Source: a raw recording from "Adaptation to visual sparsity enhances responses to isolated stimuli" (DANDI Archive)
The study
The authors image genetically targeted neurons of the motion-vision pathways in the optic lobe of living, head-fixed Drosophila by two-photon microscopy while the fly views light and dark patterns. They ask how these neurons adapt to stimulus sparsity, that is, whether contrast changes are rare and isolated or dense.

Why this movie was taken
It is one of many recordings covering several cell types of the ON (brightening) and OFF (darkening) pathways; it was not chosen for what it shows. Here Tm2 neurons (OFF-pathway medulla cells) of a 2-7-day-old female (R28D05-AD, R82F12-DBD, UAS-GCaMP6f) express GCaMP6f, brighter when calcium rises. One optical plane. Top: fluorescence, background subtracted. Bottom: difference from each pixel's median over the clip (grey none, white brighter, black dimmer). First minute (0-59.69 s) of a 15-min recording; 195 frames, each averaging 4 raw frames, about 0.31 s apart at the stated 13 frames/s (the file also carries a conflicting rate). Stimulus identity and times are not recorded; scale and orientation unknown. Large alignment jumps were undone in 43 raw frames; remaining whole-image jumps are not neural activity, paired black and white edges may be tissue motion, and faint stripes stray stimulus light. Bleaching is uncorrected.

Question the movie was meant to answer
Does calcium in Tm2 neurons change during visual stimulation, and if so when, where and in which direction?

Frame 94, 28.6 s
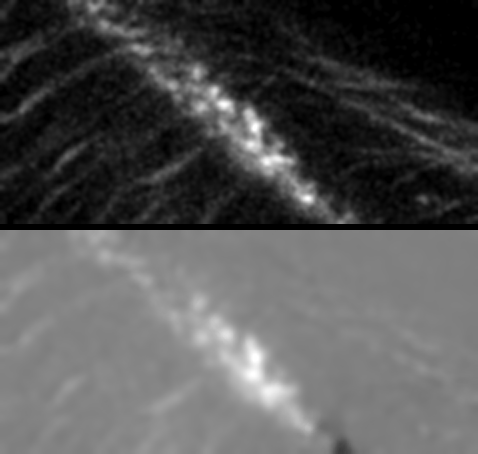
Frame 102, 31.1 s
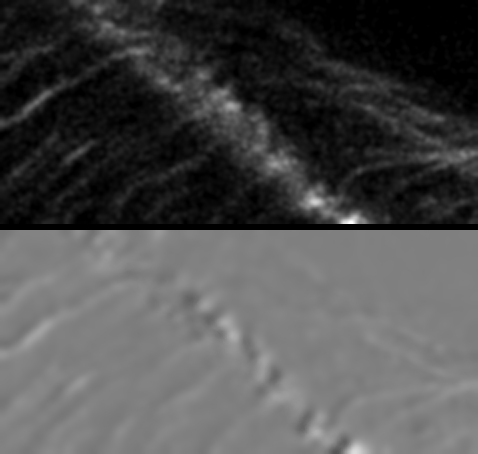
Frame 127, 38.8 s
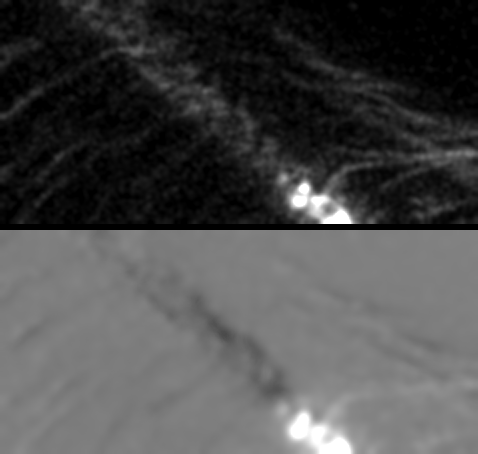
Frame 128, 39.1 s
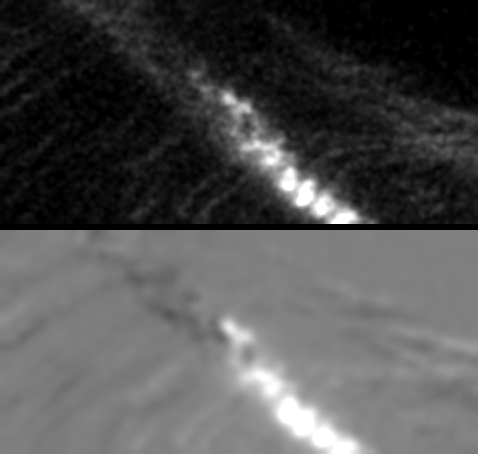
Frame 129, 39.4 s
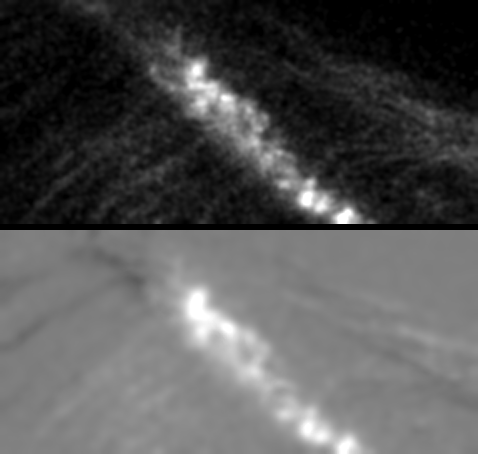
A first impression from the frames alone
Calcium falls well below baseline before each sweep and is lowest just ahead of the front. Seen: lulls of about 20-55% below median come near 27.7, 37.8, 46.5 and 55.1 s, each followed by a sweep. At 28.0-28.3 s the dimmest columns lie immediately ahead of the bright run, and at 56.6-56.9 s the extreme converging-fibre end is dim before it is reached. The same beads stay recognisable, and the dips reverse, so bleaching is unlikely. Known: bright bars lower Tm2 calcium. Inference: tonically active Tm2 terminals signal in both directions, through a bright phase or an antagonistic surround. A dip that leads the front is more specific than a global brightening.

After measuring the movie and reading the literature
Tm2 calcium dips before sweeping waves of activity
In one fly, fluorescence of darkness-sensing Tm2 neurons fell by about a third before each of four bright sweeps, perhaps because the unrecorded visual pattern went bright before it went dark; it did not repeat in two other flies, and the dimming is not firmly shown to be deepest just ahead of each sweep.

The cause of the dimming could not be tested: stimulus times, a calcium-insensitive channel and voltage are all missing. What is seen is narrower than the first reader's title.

Tm2 neurons carry darkening signals to the OFF motion detectors. In this minute, four bright sweeps cross their layer, two in each direction. Fluorescence falls below the median before 4 of 4, reaching -32 to -38%. Sliding the four-sweep train through the clip gives no lower pre-sweep level at any of 194 other positions; this holds without registration and after dividing by nearby fibres. The lulls last three or four frames and turn directly into the rise.

Depth alone is not diagnostic. Five single-frame dips of similar size occur without a sweep. Side fibres dim as well, and dividing by them shrinks the lulls to 11-25%, no deeper than some of those isolated dips. The fibres carry GCaMP, so this may be calcium or axial motion. Sharpness mostly holds, in-plane blur or misalignment changes the band mean by at most 6%, and brightness does not decline with time. Sweep 4 is also preceded by a small separate rise.

That the dip is lowest just ahead of the front is not established. Depth grades with distance from the front past p 0.05 in 1 of 4 sweeps, and in sweep 1 the gradient predates the front. A clock-locked dip fits better in two, a front-locked dip in one, with one tie.

Processing matters. Averaging four raw frames gives 0.31 s steps, similar to the time between neighbouring column groups, so it can mix dip and front; it is unlikely to create a one-second lull. Background subtraction as a fixed offset does not fit the proportional loss. The authors' alignment was corrected in 43 raw frames and my registration hit its limit at frame 90, so lull 1 is the least secure. Four events in a one-minute excerpt of a 15-minute recording is a small sample.

The lull repeats in 0 of 2 other Tm2 movies, which probably show a different stimulus sequence.

An ordinary account is most likely: a bright phase lowers calcium before a dark edge raises it. This is inference. The nearest paper opened, PMC8371135, already shows Tm2 calcium falling to bright bars, and the dataset abstract reports linear responses to dense stimuli. Only a travelling trough would be new, and the evidence for it is weak. The source paper was not available. Isolated dark edges from grey, with timestamps and a reference channel, would decide it.

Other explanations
1. Tissue motion or focus, as main or large contributor (about 20%). For: side fibres dim together with the band; equal single-frame dips without sweeps in 5 frames; large shift at frame 90; dips shrink after dividing by fibres. Against: 4 of 4 multi-frame lulls timed to sweeps, lowest of 195 shifts even after division; sharpness kept; in-plane shifts change the mean by at most 6%. Side fibres also contain GCaMP, so they cannot separate focus from calcium. Axial motion is not excluded.
2. Antagonistic surround or lateral suppression ahead of the dark edge (about 10%). For: deeper near the front at frames 127 and 154. Against: slope past p 0.05 in 1 of 4 sweeps, absent in sweep 4, pre-existing in sweep 1; lull starts across most of the layer about 0.6-1.5 s before entry; clock-locking fits 2 of 4; no dip in 0 of 2 other Tm2 movies.
3. Undershoot or decay after the previous response (about 8%). For: frames 185-186 bottom-right dimming follows a local transient. Against: the band is near median between sweep and next lull (about 104-118, 134-146).
4. Arousal or locomotion-linked change (about 7%): no behaviour record, not testable.
Bleaching and fixed-offset background subtraction are unlikely as main cause.

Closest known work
Nearest, opened (passages only): PMC8371135. Tm2 terminals respond positively to dark bars and with a calcium decrease to bright bars (FWHM about 13 degrees). Same: cell type, signal in both directions. Differs: flashed 5-degree bars, on a dark background that raised resting calcium; no moving front. Left as new: only a trough travelling ahead of a dark edge, which is not established here. PMC13211874: opened and searched for Tm2, no match. PMC6917495: not opened, abstract only; spatially offset hyperpolarisation in T5 by whole-cell recording. No paper describing a Tm2 trough ahead of a moving edge was found in 10 searches of open titles and abstracts; that is not evidence of absence.

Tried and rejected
Timing of the minimum 1-2 frames before arrival in sweeps 1-3: trivial when a dip is cut short by the front. Onset-arrival correlation (rho 0.35-0.85): the onset search is bounded by arrival. In rec_16123742, -20 to -28% before some peaks: the local baseline contained decay of the previous peak; against the clip median the level is alike before all peaks. Side fibres as a calcium-free control: they contain GCaMP. Random-time resampling (no draw of 20,000 as low): ignores autocorrelation, replaced by the circular shift, although windows and event frames were still chosen after seeing the data. Test for filled borders: found none but also missed the filled top rows visible at frame 50, so it counts for nothing; the band mask was instead cut to rows 45-205. Combining the four slope p values: chosen after seeing the data. First registration attempt failed, redone.

